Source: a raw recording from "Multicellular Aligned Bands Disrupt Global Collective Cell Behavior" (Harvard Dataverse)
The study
The authors confine primary pig aortic valve interstitial cells to circular collagen islands, nominally 400 µm across, microcontact-printed on polyacrylamide gels of about 20 kPa, and study how the cell groups behave over days in culture. The cell type is inferred from the paper; files are unlabelled.

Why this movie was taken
It is one of a series of untreated islands in standard medium (DMEM, 10% FBS), imaged about daily; other experiments used time-lapse or calcium depletion. Grey is 10x phase contrast, about 1 µm per pixel (inferred); no fluorescent marker is shown. Four frames: culture day 1 (0 h, about 24 h after seeding), day 2 (27.5 h), day 3 (50.8 h), day 4 (80.1 h). Medium was reportedly changed every 48 h, and a caspase dye (not shown) was added before imaging. The island was relocated and cropped each day, so focus, contrast and position vary; single cells cannot be followed. Background was evened out and one fixed contrast applied.

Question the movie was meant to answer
How, if at all, do the arrangement, shape and coverage of cells on a confined circular island change over four days of culture?

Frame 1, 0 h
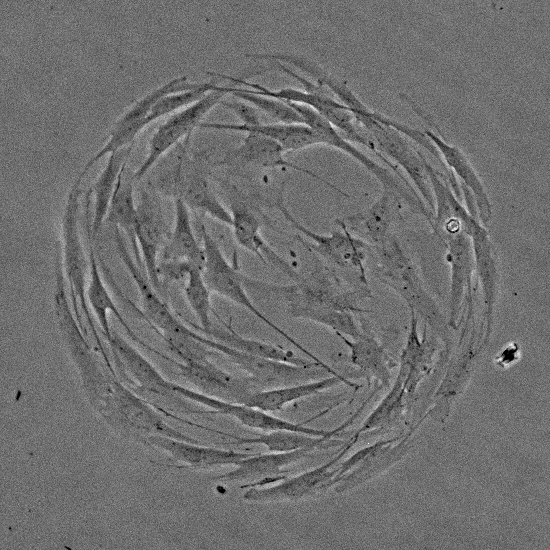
Valve interstitial cells are the fibroblast-like cells that build and maintain the matrix of the aortic valve leaflet. Here they grip a printed collagen disc, presumably through integrins, while the bare polyacrylamide around it gives them almost nothing to hold, so the disc's edge sets the limit of the group. On each disc the cells crawl, divide, touch neighbours and pull on the gel with actomyosin. In other work these cells stay unactivated on substrates of about 1-10 kPa and become contractile myofibroblasts on stiffer ones [PMC3396623], so about 20 kPa is probably stiff enough to favour the contractile state. The experiment asks whether such a group keeps its arrangement and coverage over several days.

One day after seeding, the cells have attached and spread, and the group already has a circular order. Those near the edge are long spindles lying along the circumference in bands several cells wide, probably because a cell that meets the boundary can extend only along it. Cells toward the centre are broader or stellate and send out thin processes. Their directions vary, but they are not random: most lean toward one axis from upper left to lower right. The circumferential bands turn sharply around the ends of this axis, at two points about 130 µm from the centre, the two defects expected of spindle cells in a disc [PMC8767198]. Gaps, notably in the upper interior, leave roughly a tenth of the central region bare, so the sheet is not yet confluent. One small, round, refractile body near the rim could be a rounded cell, dividing or dying, or debris; phase contrast cannot distinguish these, or show contractile force.

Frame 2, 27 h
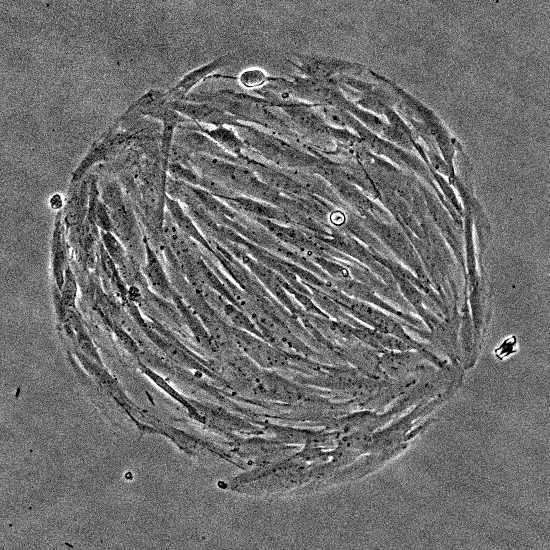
The cells have closed almost all the gaps between them, and the group now behaves as a nearly continuous, crowded sheet. Many more narrow cell bodies fill the former interior spaces, most likely through division, with some rearrangement. The outline has barely grown, so the added cells are packed inside the printed boundary.

With crowding, the weak interior bias has become strong order along the same axis. Broad, stellate cells have given way to closely packed spindles running side by side from upper left to lower right. The two turning points have moved outward with this order: at the lower right, spindles now converge to a tight point at the rim itself, while at the upper left they fan against a broad patch close to the edge, with one rod-like cell lying across them. Elsewhere edge cells still mostly follow the circumference, but at the upper left that alignment is lost just inside a thin outer layer. Crowded elongated cells align with their neighbours and a circular wall cannot satisfy that everywhere, so the mismatch collects at two places, as in a confined nematic [PMC8767198]. Whether tension is also concentrated there cannot be seen.

Near the upper rim, a rounded, refractile cell still held by two thin processes may be in mitosis, or it may be detaching. The lower-left edge is the weakest: a narrow pale gap persists inside it, and toward the bottom the rim falls about 15 µm short of the printed circle.

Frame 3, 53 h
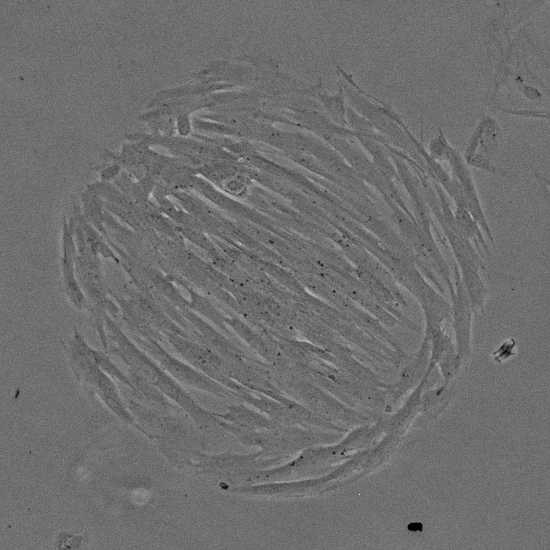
The group has kept its nearly continuous interior and its shared axis for another day, so the order looks like a lasting arrangement rather than a passing effect of crowding. Spindles still run side by side from upper left to lower right, about as parallel as before. Small pale openings remain between some of them, including inside the lower-left edge.

The main change is at the rim, which has let go of part of its printed boundary. At the upper left the edge has drawn back about 10-20 µm along a ragged stretch, and spindles now meet it end-on; a short, thick, haloed body sits beside it. At the upper right a long cell spans the disc's curve like a chord, leaving bare substrate outside it where cells lay a day ago. Contraction of edge cells, turning inward, or lost adhesion could each do this. In other confined fibroblasts, rim cells also turn from circumferential to radial, and need contractility and cell-cell adhesion to do so [PMC8478414].

The lower right has gone the other way. A curved band of long cells again wraps the rim, much as on the first day, and the interior spindles stop short of it instead of converging to a point at the edge.

Yesterday's rounded cell is no longer recognisable, which fits either division or detachment. A ring-like body in the upper-left interior is similarly ambiguous. Several spread cells now lie beyond the upper-right edge, so the confinement is not absolute, though their origin is unknown. Softer contrast here says nothing reliable about cell thickness.

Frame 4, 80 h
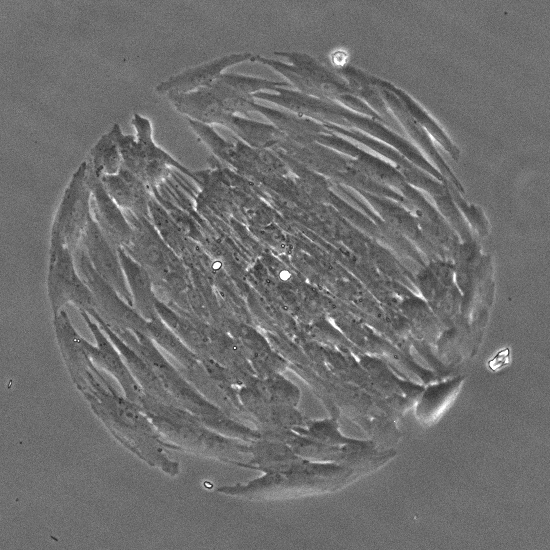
The group has torn open at a few points of its rim while the interior remains a nearly continuous sheet on the same axis, which has shifted by less than 10° since the second day. Cells have re-covered much of the edge they had given up, so the boundary again follows the printed circle along the upper right and most of the left. In the middle of the upper-left stretch, however, a notch of bare substrate now cuts about 90 µm inward from a mouth about 50 µm wide. It runs along the cell axis, at the upper end of the earlier ragged patch; cells at the patch's lower end still hold the edge. Smooth free edges and taut strands beside the notch suggest cells pulling on fewer remaining attachments. Probably actomyosin tension outgrew cell-matrix or cell-cell adhesion, but weakened collagen anchorage or cell death could also open it.

At the lower right, the band that wrapped the rim is no longer continuous, and a thick, haloed body sits where spindles converged on the second day, perhaps a lifted or bunched edge. Both ends of the axis have therefore failed, consistent with tension gathering at defects, as proposed for holes in epithelial sheets [PMC13469578]. The smaller lower-left breach is different: it opens beside a free cell tip where the rim was already incomplete on the first two days.

The central cells have become a dense, granular, finely ridged mass, perhaps thicker, with two highly refractile bodies on it and a rounded cell at the upper rim, which may be dying or dividing. Lens-shaped spaces separate many flanking spindles, although sharper contrast exaggerates them. The spread cells just outside the upper-right edge are gone.

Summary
Valve interstitial cells grip a printed collagen disc whose edge limits their spread, and neighbours align as they crowd. At 0 h (day 1), spindles followed the rim around a sparse interior of broad cells that already leaned weakly toward an upper-left to lower-right axis. By 27 h the cells had nearly filled the disc, most likely by dividing, and packed side by side along that axis, converging at the lower-right rim and fanning against the upper left. At 51 h the interior stayed nearly continuous and equally parallel, but the rim had drawn back 10-20 µm at the upper left and upper right, while a curved band again wrapped the lower right. By 80 h cells had re-covered much of that edge, yet a notch about 90 µm deep had opened at the upper left, the lower-left edge had a smaller breach, and the lower-right band was disrupted. Smooth free edges and taut strands suggest that contractile tension outgrew adhesion, although failing collagen anchorage or cell death could contribute. Phase contrast shows none of these causes directly.

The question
The movie answers much of it. Arrangement changed from a circumferential ring around a weakly biased interior (0 h) to one strong axis (27 h), which persisted within 10° through 80 h while circumferential order was lost at the upper-left rim. Shape changed from broad or stellate to elongated inside the disc between 0 and 27 h. Coverage of the central region rose from about 90% to nearly complete and stayed so; later losses were local, at the rim, partly reversed between 51 and 80 h, and deepest at one end of the axis. Daily sampling hides when and how each change happened, and changing contrast makes small gaps uncertain. Three untreated sister islands also gained a shared interior axis by their second day, and all had disrupted rims near one or both ends of it in their last frame, so this island is not an exception, though four islands give no reliable frequency.

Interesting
First, the final axis was already present at 0 h, as a weak interior bias and two turning points of the rim cells that then moved outward. This is clear here, but two of the three sister islands showed almost no interior bias on day 1, so an early bias is not required. Time-lapse from seeding, with orientation mapped across many islands, would test how often it predicts the later axis.

Second, the largest breach formed where spindles had met the rim at 27 h, the opposite end was also disrupted, and sister islands broke in the same relation to their own axes. Aligned cells may load the rim at their ends. I am fairly sure of the location, but not of the cause. The lower-left breach has another likely origin, since that rim was incomplete at 0 and 27 h. Traction force microscopy before rupture, plus myosin inhibition, would test it.

Third, the rim at 51 h withdrew from stretches that cells held again at 80 h, so detachment was not simply progressive and the collagen there could still support cells. Why the upper-left notch deepened while nearby edge recovered is unknown. Frequent time-lapse with stained collagen and focal adhesions could tell whether the notch had lost its print or only its cells.

